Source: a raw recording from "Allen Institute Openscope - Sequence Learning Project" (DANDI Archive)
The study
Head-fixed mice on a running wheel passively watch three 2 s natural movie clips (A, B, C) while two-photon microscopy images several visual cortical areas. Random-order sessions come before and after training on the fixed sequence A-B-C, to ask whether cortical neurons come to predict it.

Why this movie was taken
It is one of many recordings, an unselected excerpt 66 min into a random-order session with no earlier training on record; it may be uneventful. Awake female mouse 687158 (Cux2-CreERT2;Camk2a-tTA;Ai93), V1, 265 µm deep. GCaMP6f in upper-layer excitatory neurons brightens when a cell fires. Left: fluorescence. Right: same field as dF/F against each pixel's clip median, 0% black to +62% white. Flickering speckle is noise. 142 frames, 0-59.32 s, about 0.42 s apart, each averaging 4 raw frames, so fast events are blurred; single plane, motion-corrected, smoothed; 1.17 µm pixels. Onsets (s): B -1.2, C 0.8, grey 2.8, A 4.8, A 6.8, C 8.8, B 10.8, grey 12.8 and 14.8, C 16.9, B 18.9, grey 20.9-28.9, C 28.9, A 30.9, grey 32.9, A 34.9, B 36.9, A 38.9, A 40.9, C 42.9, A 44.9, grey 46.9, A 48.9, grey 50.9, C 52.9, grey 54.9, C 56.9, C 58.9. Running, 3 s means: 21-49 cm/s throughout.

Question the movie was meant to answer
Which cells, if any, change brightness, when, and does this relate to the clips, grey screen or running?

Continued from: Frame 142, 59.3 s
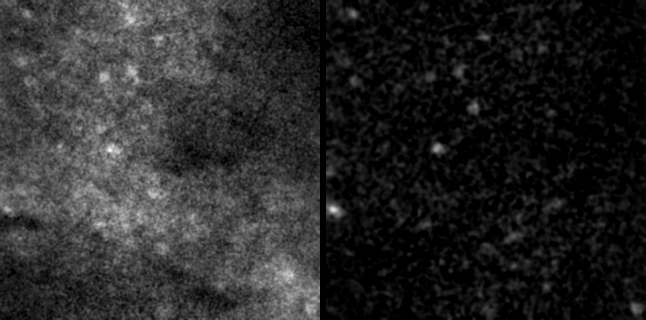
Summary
Layer 2/3 pyramidal neurons combine visual drive, local inhibition and internal input, so only a few fire strongly at once. In this V1 field, activity passed among scattered cells in transients of about a second, with strong bursts lasting several. On average about four sites were active on grey and eight to ten during clips. A top-edge cell fired late in all four B's (0.8, 12.6, 20.6, 38.7 s). A lower pair marked late C: the upper cell fired in five of seven C's and the lower in five, weakly at 44.6 s, but the lower also fired in A's (7.2, 41.7 s). Clip A recruited changing sets; the left, central and lower-right cells of 5.9-6.7 s and 32.4 s are different neurons. The soma that dominated B at 0.0 s fired again in B at 19.8 s, but also at an A-to-C cut (8.8 s). Diffuse signal, probably neuropil, rose when clips replaced grey and fell at every return to grey. Strong bursts persisted on grey (14.3, 21.9-26.9, 51.7, 56.0 s). The movie ends with weak, scattered activity early in a repeated C.

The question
The movie answers it partly. Many cells changed brightness, and more repeated at a fixed clip delay than when the clip schedule is shifted against the activity, so some clip locking is real. The best candidates are the top-edge cell, 1.7-2.0 s into four of four B's though weakly in two, and the upper late-C cell, 1.4-1.8 s into five of seven C's. The soma of 0.0 s is not B-specific, and a different cell dominated B at 37.9 s. A's responses were less reliable; a corner cell fired 1.1-1.3 s into three of the first four A's, then in none of the last four. Grey lowered shared activity without silencing cells. Running never stopped, so its effect cannot be tested here. A missed response may still hide spikes: in this mouse line, population imaging detects few isolated single spikes (PMC8060029). Few repeats prevent firm claims of selectivity for any one cell.

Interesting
1. Diffuse signal rose at all seven grey-to-clip switches, barely at 56.9 s, but at only three of twelve movie-to-movie cuts, once strongly (A to A, 41.2 s). This could be shared input that adapts during continuous stimulation; in other work V1 neuropil responds more reliably than nearby somata (PMC5519560). Clip A's opening came with very different signal after grey than after B, so leaked screen light alone cannot explain it. A later recording of this mouse standing still also shows rises at six of seven such switches, so running is not required. I am fairly confident of the pattern, less of its cause; a calcium-independent reference label would exclude focus shifts.

2. The late-C and late-B cells kept their timing while their strength varied several-fold, and sometimes failed. This fits V1 movie responses reported as sparse, well-timed but stochastic spiking episodes, with gain that varies over weeks (PMC8397750). I am moderately confident of the timing, not of why gain changed. Many repeats with pupil and eye recordings would test it.

3. A left-edge cell fired on each grey period up to 28 s and rebrightened repeatedly (21.0-26.9 s), and an upper-central cell burst twice about 1 s after B gave way to grey. These could reflect internal drive or delayed offset responses; I am confident of the refiring, not the source. Long grey periods after each clip, with running and stationary bouts, would separate these.

